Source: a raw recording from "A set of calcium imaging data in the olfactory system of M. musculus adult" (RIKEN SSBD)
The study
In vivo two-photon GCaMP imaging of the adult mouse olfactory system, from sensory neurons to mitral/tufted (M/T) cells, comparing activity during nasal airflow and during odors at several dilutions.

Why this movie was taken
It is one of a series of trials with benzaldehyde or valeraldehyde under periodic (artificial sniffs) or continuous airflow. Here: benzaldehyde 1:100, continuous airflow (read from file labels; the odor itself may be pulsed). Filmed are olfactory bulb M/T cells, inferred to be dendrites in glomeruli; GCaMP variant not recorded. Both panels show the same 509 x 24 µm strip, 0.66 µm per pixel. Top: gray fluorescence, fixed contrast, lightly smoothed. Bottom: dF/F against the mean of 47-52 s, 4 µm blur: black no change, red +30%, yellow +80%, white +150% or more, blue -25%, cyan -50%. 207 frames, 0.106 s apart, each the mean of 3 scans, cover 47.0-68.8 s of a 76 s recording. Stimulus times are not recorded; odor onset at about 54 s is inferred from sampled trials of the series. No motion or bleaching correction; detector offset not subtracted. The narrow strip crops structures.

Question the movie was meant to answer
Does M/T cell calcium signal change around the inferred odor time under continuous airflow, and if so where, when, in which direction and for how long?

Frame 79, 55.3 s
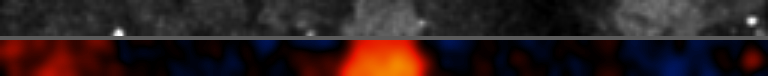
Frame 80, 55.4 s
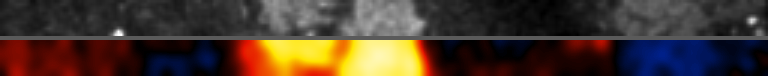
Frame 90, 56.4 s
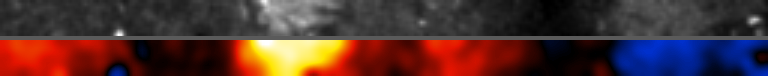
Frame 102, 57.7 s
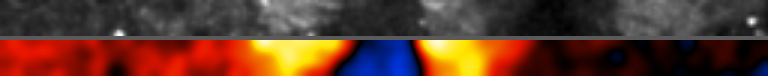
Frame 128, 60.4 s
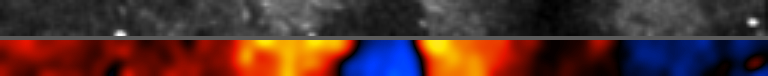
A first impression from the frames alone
The first-responding tuft bursts, then stays suppressed long after the pulses end, with no rebound. Seen: the tuft goes from baseline to about +45% in one frame and to about +115% in the next. It crosses below baseline near 56.8 s and holds about -20 to -25% until 68.8 s. The 0.6 s pulsing stops near 61.1 s without any recovery or rebound. Established: slow GCaMP decay cannot undershoot baseline, and after-hyperpolarisation from a burst of about 1 s would not normally last 12 s. Inference: the highest-affinity sensory axons may fail under strong drive (depolarisation block) and silence both odor and airflow input to this glomerulus. Sustained GABAergic inhibition is the main alternative. The missing rebound and weak pulse modulation lean toward lost input but do not prove it. If so, the most sensitive glomerulus would report a strong odor as an onset burst followed by silence.

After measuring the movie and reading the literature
Strong odor erases one glomerulus's airflow rhythm
In three of three trials a strong benzaldehyde stimulus made one odor-processing unit of the mouse olfactory bulb burst for about a second and then go dark for at least 12 seconds, and in the only one of those trials with rhythmic airflow its response to airflow also became undetectable, for reasons not yet tested.

First, what could not be tested: sensory-axon signals, dilutions, GABA block and the last 7 s of the recording are not available. The cause of the suppression is therefore inference.

What is seen is solid. In 3 of 3 benzaldehyde trials one glomerular tuft bursts, falls below rest in roughly one and a half seconds and stays there to the end of the movie. In 0 of 3 valeraldehyde trials does it do so during odor. Duplicated frames, clipping, saturation, bleaching and drift do not explain it.

Trial 106, the only benzaldehyde trial with periodic airflow, tests whether the suppressed tuft still answers airflow. Before odor it follows every cycle with amplitude 19.7. During odor the rhythm is 0.47 and afterwards 0.20. An injection control shows 5% of the original would be clearly visible and 2% would be marginal, so the rhythm is below about 5% and not proven absent. Airflow continues: the far-right glomerulus retains 84% late, L1 66% and A 60%. The hole matches one glomerulus outline. Averaging and smoothing cannot be responsible, because the same pixels show the rhythm beforehand.

Valeraldehyde drives this tuft strongly yet preserves its rhythm (136%), which dips to 55% after offset and recovers to 99%. At similar mean brightness the rhythm is 10.2 after valeraldehyde but 0.3 under benzaldehyde.

Several results limit the claim. Tuft C also loses most of its small airflow rhythm, to 28% after benzaldehyde and 22-31% after valeraldehyde, so partial loss is not unique; the middle tuft is the extreme case. C is bright meanwhile, so a weaker rhythm need not mean missing input. The burst decays over 0.62-0.67 s. At its floor the indicator may be insensitive.

I favour loss of sensory input, by depolarisation block or extreme peripheral adaptation (about 55%): suppression of another glomerulus left its rhythm visible, and self-driven inhibition should relax once input is lost (inference). Inhibition from neighbours that stay excited is a serious rival (about 33%), supported by published pharmacology. Wild-type receptor neurons also resisted silencing in one study.

The nearest paper opened, PMC8059884, reports adaptation, weaker inhalation coupling at high concentration, and M/T suppression accompanied by reduced glutamate. What remains new is narrow: after an onset burst one glomerulus shows no detectable airflow rhythm for about 8 s after odor pulses end, while other glomeruli keep theirs, in 1 of 1 testable trial. The likely source paper (Iwata 2017) and Lecoq 2009 could not be read, so either may already contain it. The claim covers one glomerulus, one field and one odor concentration.

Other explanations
1. Sustained inhibition from excited neighbours: about 33%. For: A is excited within a frame or so and A and C stay excited to the end, matching the suppression; PMC8578712 finds M/T suppression resistant to GABA-B block and removed by glutamate blockers. Against: rhythm below about 5%, sharp one-glomerulus border, and another suppressed glomerulus keeps its rhythm. Timing does not decide it: C crosses threshold about 3-11 frames after the middle tuft, but small earlier rises in C (real or scattered light) exist and A is nearly simultaneous.

2. Depression at the sensory synapse or M/T-intrinsic after-hyperpolarisation: about 8%. Against: about 6 s of strong valeraldehyde drive leaves only a short, recovering undershoot.

3. Receptor antagonism by benzaldehyde: about 2%. Does not predict the initial burst.

4. Artefact or indicator floor accounting for the suppression itself: about 2%. Against: 3 of 3 trials, confined to a glomerulus. The indicator floor could, however, exaggerate how complete the rhythm loss is.

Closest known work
Nearest opened: PMC8059884 (Moran 2021; passages). Same: transient onset responses, more adaptation and less inhalation coherence at higher concentration (0.86 to 0.56 over 10x), M/T suppression usually with reduced glutamate. Differs: passages read do not report one glomerulus losing its odor-free airflow rhythm for seconds after an odor while others keep theirs. That, in one glomerulus and one trial, is what is left as new.

PMC6666444 (Lecoq 2009): not available; via citing papers, fast peripheral adaptation at high concentration. Possibly nearer than anything opened.

PMC7198493 (Nakashima 2020; passages): OMP-lacking receptor neurons burst then fall silent from depolarisation, also to mechanical stimuli; wild-type neurons kept firing. Receptor-neuron recording, not bulb.

PMC4585128 (passages): 30 s odor lowers later glomerular responses to about 70% for minutes, attributed to peripheral adaptation; no airflow test.

PMC8578712 (passages): pharmacology of M/T suppression; supports the inhibition rival.

PMC5890244 (passages): M72 sister M/T cells keep excitatory responses to the strongest ligand across concentrations; differs.

PMC7378796 (passages): sniff-locked sensory and M/T signals; background only.

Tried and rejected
Could processing produce it? Three-scan averaging (0.106 s) and light smoothing cannot remove the rhythm, since the same pixels show amplitude 19.7 before odor under the same processing. Gamma and fixed contrast do not clip it (no zero pixels). No projection is stated. The dF/F panel depends on the baseline window, but the gray panel shows the drop independently. The excerpt hides recovery after 68.8 s. Bleaching, drift, duplicated frames and saturation do not explain it.

Scattered light from neighbours could only add residual signal (px 430-450 show amplitude 8-9 during odor, px 360-410 show 0.4-1.1).

Withdrawn after checking: 'rhythm 0.00-0.04, hence absent' (detection limit is about 5%); 'all neighbours keep their rhythm' (C does not); 'highest affinity'; and C's later rise as evidence against lateral inhibition. Baseline similarity of 104 and 105 (32 vs 33) suggests recovery between trials only if file number is trial order.

